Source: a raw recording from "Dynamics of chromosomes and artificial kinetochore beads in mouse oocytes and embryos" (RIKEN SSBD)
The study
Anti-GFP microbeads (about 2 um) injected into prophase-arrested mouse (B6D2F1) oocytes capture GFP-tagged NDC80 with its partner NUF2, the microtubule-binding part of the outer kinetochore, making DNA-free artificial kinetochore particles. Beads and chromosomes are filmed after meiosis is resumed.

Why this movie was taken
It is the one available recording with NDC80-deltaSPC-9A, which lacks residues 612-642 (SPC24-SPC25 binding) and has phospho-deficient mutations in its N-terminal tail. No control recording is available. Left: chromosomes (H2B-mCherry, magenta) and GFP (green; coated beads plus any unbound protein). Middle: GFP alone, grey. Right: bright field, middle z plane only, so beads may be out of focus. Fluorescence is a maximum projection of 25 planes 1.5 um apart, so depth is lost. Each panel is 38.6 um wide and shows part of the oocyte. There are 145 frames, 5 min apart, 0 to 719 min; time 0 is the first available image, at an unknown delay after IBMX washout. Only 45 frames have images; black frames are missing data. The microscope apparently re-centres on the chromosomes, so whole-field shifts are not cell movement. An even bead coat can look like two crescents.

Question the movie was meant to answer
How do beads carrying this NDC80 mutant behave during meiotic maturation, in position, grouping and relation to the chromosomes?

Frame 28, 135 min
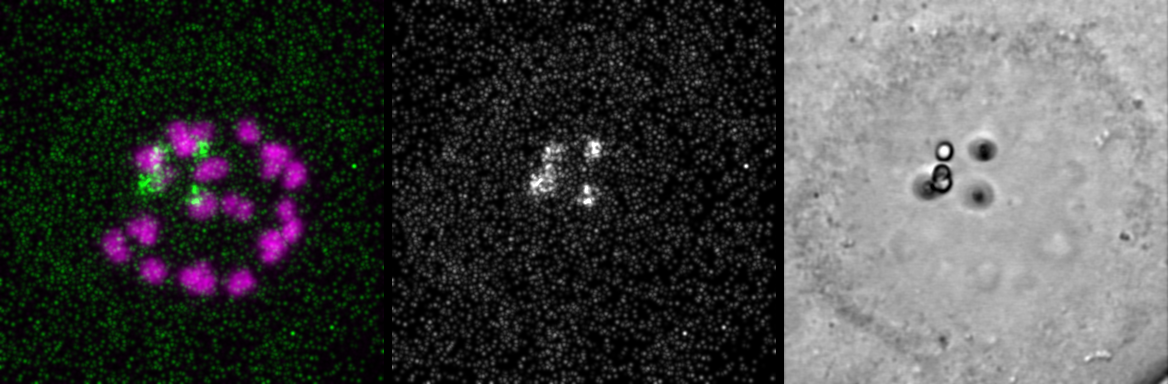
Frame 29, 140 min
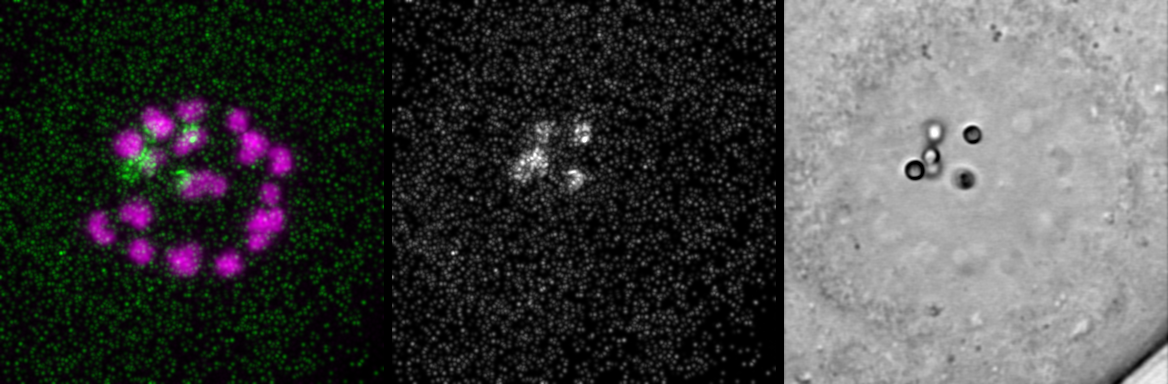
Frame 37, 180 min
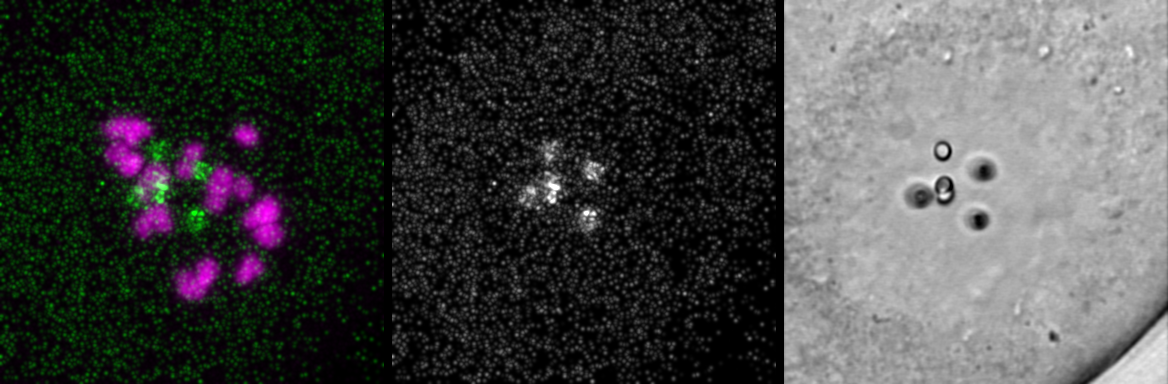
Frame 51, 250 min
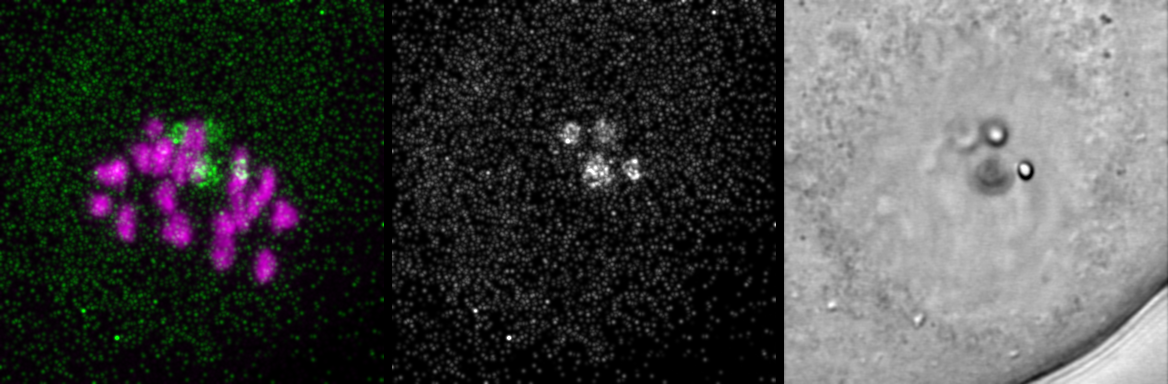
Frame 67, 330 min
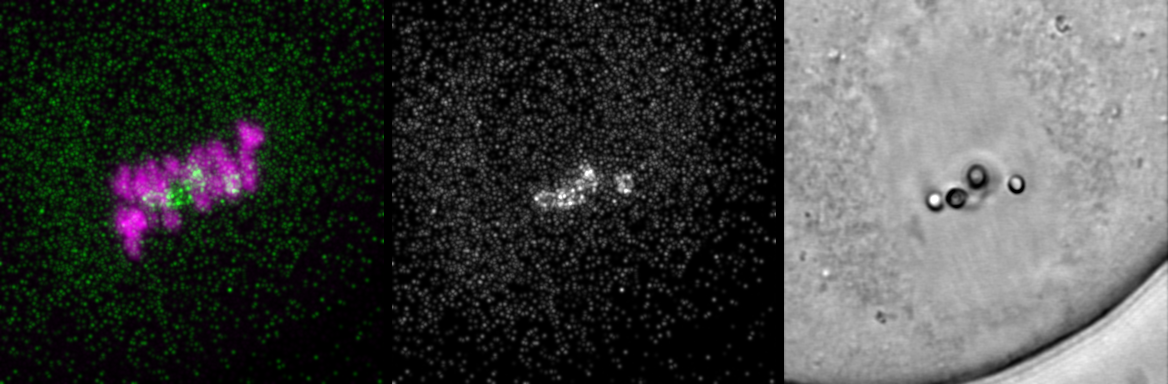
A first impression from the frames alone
Beads hold a nearly fixed formation in prometaphase while bivalents move past them, then reach the equator late. Seen: bright field shows almost the same five- to six-bead pattern at 135, 140 and 180 min, and the four bead sites keep a similar rhomboid at 250 and 265 min, while bivalents regroup around them. As the chromosome array narrows, two beads are left poleward (265 min). All visible beads then join the plate by 300 min. Inference: the beads seem to have two mobility states, first held or caged and later transported. Stable, phosphorylation-resistant NDC80 grip on many microtubules would give this. So would steric caging of 2 um particles in a microtubule mesh that becomes passable once parallel bundles form. The apparent poleward position at 265 min may mean that chromosomes left the beads behind, not that beads moved to a pole.

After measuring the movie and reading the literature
Artificial kinetochore beads spread slowly, then align late
In one maturing mouse oocyte, beads coated with a kinetochore protein kept a recognisable but slowly spreading arrangement for about 45 minutes and later joined the chromosomes at the spindle equator, but whether the beads really moved less than the chromosomes was not established.

The test that the headline most needs, the same tracker on beads and bivalents, did not support it. The tracker lost a bead in 3 of 4 steps, and its bead residuals were below the bivalent median in only 2 of 4. The contrast reported in checks sets hand-guided bead positions against automatic bivalent tracks. Three-dimensional tracks, labelled microtubules and control beads are unavailable.

What is seen is narrower. The beads, first a clump, lie in one patch within the ring of chromosomes. In 5 of 5 imaged frames from 135 to 180 min the same five sites can be recognised in bright field and GFP, and with hand-guided positions the set changes by only 0.2-0.6 um rms in each of 4 steps. Three of the beads keep their focus sign throughout. Yet the set is not locked: spacing grew about 45% from 95 to 135 min and 10-15% more by 180 min, with about 9 degrees of turning. Chromosomes visibly regroup meanwhile, but the measured difference shrinks to 0.73 against 0.86 um over 45 min, and some small groups of bivalent pairs were as quiet as bead pairs or quieter.

Survival of the formation to 250-265 min is not established. The 250 min shape fits no better than some random patterns, that at 265 min fits better but only after a 48-degree turn, and focus signs have changed.

Late arrival is seen in this one oocyte. At 265 min one of four resolved sites lies 2 um beyond the chromosome array and one lies at its edge; at 290 min one of five is outside; at 300 min none is. The group is off-centre until about 330 min. Whether chromosomes or beads moved apart before 265 min is unsettled.

The two-state idea, held then transported, is therefore untested. A dispersing clump that congresses as the array narrows needs less. Caging and a stable 9A grip remain possible.

Maximum projection, smoothing and missing frames could have produced part of the bivalent contrast and hidden bead motion in depth; they did not create the bright-field bead pattern, which is a single plane.

The nearest opened paper, PMC12214816, measures NDC80-NUF2 bead distances from the equator and cites Asai et al. 2024 for efficient bead alignment. The likely source paper could not be read. What might be new is only the early, slowly widening pattern, in one oocyte. The search covered titles and abstracts only.

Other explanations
1. Measurement contrast: hand-placed crisp beads against automatically tracked, overlapping, turning bivalents (about 15% as the whole explanation of the apparent difference, and certainly a part). For: with the same tracker, beads are not consistently lower; bivalents 'move' 0.7 um in 5 min. Against: the bright-field pattern is plainly alike in 5 of 5 frames, and the automatic bead errors are tracker jumps to wrong targets, not bead motion.
2. Steric caging of 2 um particles in the microtubule mass, later released (about 15%). For: recognisable set for 45 min. Against: gradual widening; shape not securely traceable after 180 min. Untested: no uncoated beads.
3. Stable, phosphorylation-resistant NDC80-9A grip (about 10%). For: PMC12214816 states that 9A kinetochores have hyperstabilized attachments. Against: beads still rearrange and align. That paper cites NDC80-NUF2 beads as aligning with cold-unstable attachments, which was not shown for 9A. Untested: no wild-type or 9D beads.
On chromosomes leaving two beads behind, 250-265 min: bright-field registration suggests the most poleward bead moved about 0.9 um poleward and the chromosome centroid about 0.8 um the other way. Correlation is only 0.50 with a near-equal alternative, so this is unsettled (plus hand arithmetic).

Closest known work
Nearest opened: PMC12214816 (passages only). 2.0 um anti-GFP beads with NDC80-GFP and NUF2 in mouse oocytes; the Fig EV8 caption gives live imaging and bead distances from the equator, with >5 um called misaligned. Same: bead alignment in meiosis I. Different: described as NDC80-GFP rather than deltaSPC-9A; proTAME present; three beads per oocyte; no bead-to-bead shape reported in the passages read. Left as possibly new: only the recognisable, slowly widening bead pattern before alignment, in one oocyte.
PMC12457643 (opened; passages only): chromosomes congress along the surface of the spherical spindle to the prometaphase belt, then align as the spindle elongates. This is the normal background; no bead experiment in the passages read.
PMC2664963 (opened; passages only): DNA beads in mouse meiosis II spindles stay at the equator in metaphase. Different: chromatin beads without kinetochores; meiosis II.
PMC8024892: attempted, not in the open collection.

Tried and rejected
My first draft said independent patch tracking agreed that beads move less. That was wrong: a check patch-tracked only bivalents and used hand-read bead positions for four sites. Run on both, the tracker lost beads and gave no consistent difference. Whole-field drift: rejected, since rigid fits and pair distances ignore it. Projection: maximum projection removes depth, so it can hide bead motion in depth and create apparent bivalent motion by overlap or merging. The single-plane bright field independently shows the bead pattern and broadly kept focus order at 135-180 min, so projection alone did not create that pattern, but it could have created part of the bivalent contrast. Excerpting: only 5 frames image the 135-180 min period and gaps reach 40 min after it, so bead identity later is insecure and motion between frames is unseen. Fluorescence smoothing limits bead localisation: GFP and seed positions differ by up to about 8 px, 0.8 um. Long bivalent chains were too sparse, so 30 and 45 min matching was direct and may mislabel bivalents. Cell-frame registration is weak.

